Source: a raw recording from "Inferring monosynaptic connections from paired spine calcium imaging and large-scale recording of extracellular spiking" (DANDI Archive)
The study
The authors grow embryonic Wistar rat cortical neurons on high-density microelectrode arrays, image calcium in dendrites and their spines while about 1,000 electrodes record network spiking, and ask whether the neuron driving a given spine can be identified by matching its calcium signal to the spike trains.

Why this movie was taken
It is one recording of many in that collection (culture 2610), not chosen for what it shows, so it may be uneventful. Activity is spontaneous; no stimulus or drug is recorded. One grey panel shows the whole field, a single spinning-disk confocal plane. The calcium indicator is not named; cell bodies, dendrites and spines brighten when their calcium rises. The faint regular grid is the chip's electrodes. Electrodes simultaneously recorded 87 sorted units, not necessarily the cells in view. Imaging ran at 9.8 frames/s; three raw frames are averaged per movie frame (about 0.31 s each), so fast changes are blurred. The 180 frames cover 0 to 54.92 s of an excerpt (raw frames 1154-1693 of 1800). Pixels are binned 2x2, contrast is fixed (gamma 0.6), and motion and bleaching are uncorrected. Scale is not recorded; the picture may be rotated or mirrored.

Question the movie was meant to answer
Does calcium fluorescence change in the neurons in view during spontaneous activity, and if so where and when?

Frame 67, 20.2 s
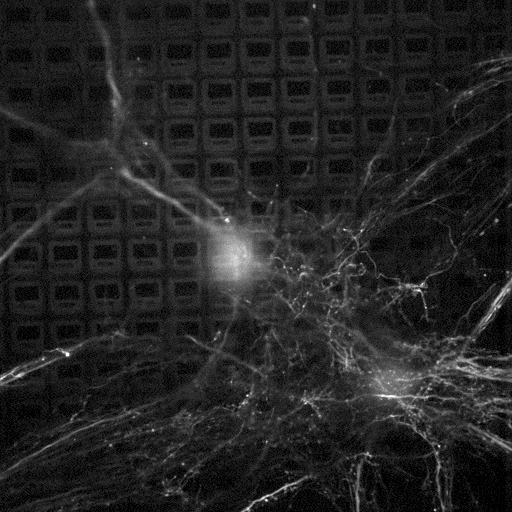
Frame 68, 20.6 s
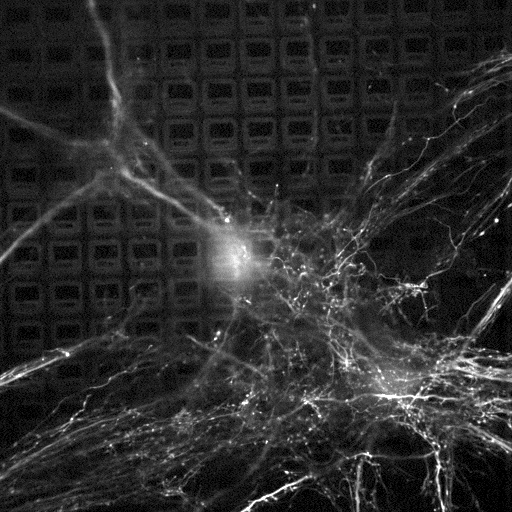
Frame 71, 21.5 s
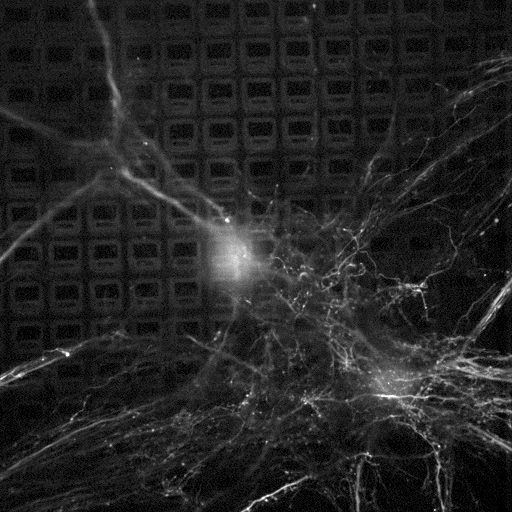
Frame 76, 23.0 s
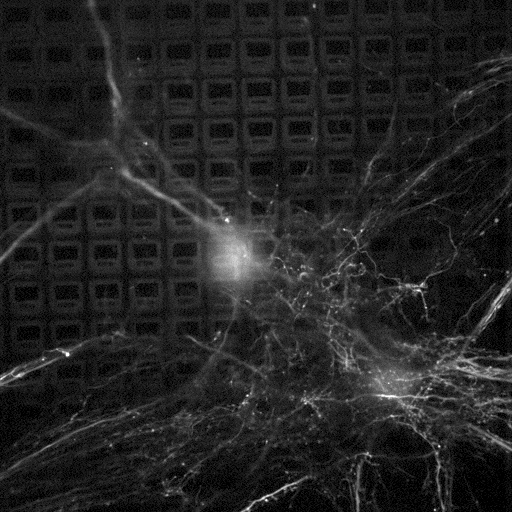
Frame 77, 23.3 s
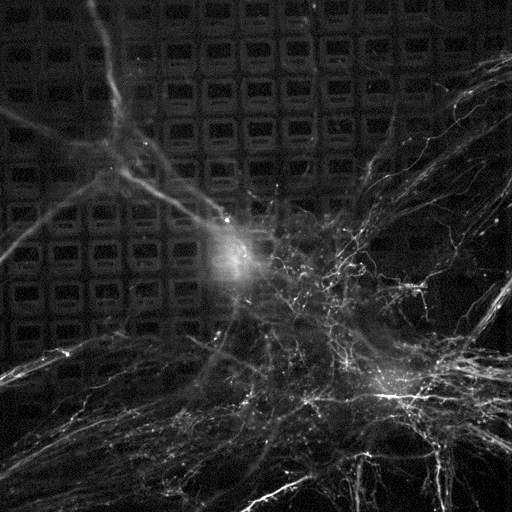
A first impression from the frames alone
Beads light beside a dendrite that itself stays quiet: candidate synaptic input during bursts. Seen: at 15.6, 17.2 and 53.1 s, small beads along and just below this process stand out, while its smooth shaft stays near its quiet level. At 38.0 and 41.1 s the shaft and its protrusions brighten together. Established: NMDA-receptor entry can raise calcium in a spine without back-propagating spikes, but presynaptic boutons touching the shaft would look the same. Inference: strong bursts in which the large neuron does not fire remove the whole-cell signal that hides single inputs, so these beads are good candidates for the spine-to-spike matching the study wants. The notes treated burst-locked beads as uninformative. Identity is uncertain.

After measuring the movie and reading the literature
Axon beads light beside a quiet dendrite
Small beads next to a nerve cell's branch light up while the branch stays quiet, but 9 of 11 measured spots stay dim when the branch itself is active, so they look like swellings of a separate passing axon and not like the branch's own spines.

What could not be tested comes first. Nothing here labels axon or dendrite, receptors were not blocked, and the raw frames and unit spike trains were not available. What is seen is which spots brighten together; "axon", "bouton" and "dendrite" are inferences.

The first reader saw beads light beside a quiet, protrusion-bearing process. That is real but less regular than stated. The beads light clearly in 7 events and weakly in an eighth. In 3 of the 7 the shaft stays below 10% of its maximum; in the other four it reaches 13-48%. Some strong network bursts do not light them (frame 89). Drift, saturation and repeated frames do not explain this, and linear averaging and binning cannot make neighbours alternate.

The useful test is the reverse one. In 4 of 4 large shaft events, 4 of 4 protrusion sites fill, yet 9 of 11 bead sites stay low; two overlap the dendrite and cannot be assigned. Spines normally fill when spikes invade their dendrite (PMC6664352), so the nine are unlikely to be this dendrite's spines. They form a string beside and below the process, with two segments further down that touch no protrusion yet share its timing. Varicosities on a crossing axon are the simplest reading, which largely meets the first reader's own refuting condition. Whether it is one axon is open: much of the field shares the timing, a distant bundle matches about as well as the beads match each other, and bead ratios are steady in only 4 of 8 events.

The synaptic-input idea keeps one weak foothold. At 53.1 s, two sites at protrusion tips exceed prediction by 31% and 41% of their signal. The in-sample 16 and 14 s.d. looked decisive, but leaving each event out shows ordinary errors up to half that size, and against two of three reference segments the first site's ratio is only slightly above its previous range. Both sites err with the same sign in 7 of 8 events, which a second bundled axon explains better than independent spines.

Three other movies gave no clear repeat. Four spots flagged in one of them lie on a thick process or on fibres, and in the other two nearly everything fires together.

The practical point is an inference from this single case: a bead beside a dendrite that survives shaft subtraction can still be a bouton, and checking whether it fills in whole-cell events is a cheap test. The confound is already recognised (PMC6477507). The source paper was not found; the record lists spine and shaft ROIs only.

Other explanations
(a) The nine low sites are this process's spines lit by NMDA-receptor calcium: about 5%. Against: no filling in 4 of 4 shaft events; two sites touch no protrusion. A bead could be a spine of another, unseen dendrite; that is not excluded and is within the remaining probability.
(b) A spine head adds light under a bouton at some contacts: about 12% (novel case).
(c) Two or more axons bundled together, only one adding at some sites: about 55%. For: at the two deviating sites the unexplained part has the same sign in 7 of 8 events (both negative at 11, 50, 52, 56; both positive at 42, 68, 174), as one shared extra fibre would give and independent spine synapses would not. Against: no separate second strand is resolved; faint residual near (400,311) and (406,317) is only a hint.
(d) Drift, focus or display as cause of beads bright with shaft silent: <3%. Beads and the adjacent shaft go opposite ways, and the reverse occurs in 4 of 4 shaft events. A local focus change at frame 174 is unlikely (blob centroid x 414.2-414.5, y 293.3-293.7; baseline 611 against 624) but not excluded.
(e) Spill-over from bright neighbours: explains the 18-48 units at the less clean beads in shaft events and probably the mixed sites.
(f) Averaging, binning and excerpting: averaging three frames and binning 2x2 is linear and cannot make neighbouring sites alternate, so it did not create the main effect. It does merge bouton and spine into one pixel and hides their order. The 494.3 display floor and 8-bit gamma coarsen dim values, so "silent" means below a few units. The excerpt is 540 of 1800 raw frames, so only 8 bead events are seen.

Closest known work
Nearest opened: PMC6664352 (passages), a review. Same: spikes fill shaft and spines, synaptic input stays in the spine, shaft signal is removed by regression, and the isolated spine signal correlates with the apposed bouton (Fig. 8). It also reports >10-fold variation across boutons of one neuron. Differs: two colours separate bouton from spine, in vivo. Left as new here: only the single instance, in one-colour culture imaging, where a natural shaft-event test separates 9 of 11 spots from the dendrite.
PMC6477507 (opened at passages): calcium in many boutons in culture; states that non-targeted dyes do not tell pre- from postsynaptic sites without further labelling. Same confound; targeted sensor and evoked activity differ.
PMC3197663 (opened at passages): boutons contacting several spines in culture, two labels; structural, no calcium in the passages read.
PMC6541874 (abstract only): single-spine NMDA-receptor calcium in cultured hippocampal neurons.
PMC3269225 (abstract only): mapping presynaptic cells to spine calcium with uncaging.

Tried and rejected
Beads as parts of the process: rejected for 9 of 11 sites. One axon proven by shared timing: rejected. Constant bead ratios as proof of one source: rejected, they hold in 4 of 8 events. Upper protrusions responding in bead-only bursts: fit weights about 0. Repeated extra response at lower protrusions: in-sample, (415,289) and (408,291) show -3 to 8 at frames 50, 52, 56 and 18 and 17 at 174 (noise 10.4 and 5.2), so weak and single. Frame 42 also gave unexplained spots at (426,292) and (413,293), 8.6 and 7.6 s.d., so the one-component model is imperfect. In-sample s.d. values for frame 174 replaced by leave-one-event-out values. My earlier statement that pixels between beads do not change is withdrawn: (421,293) rises 17-30 units in most bead events. Bead-to-dendrite order cannot be resolved at 0.31 s. Matching to the 87 units was not possible. A check failed on an import and was rerun as a check.

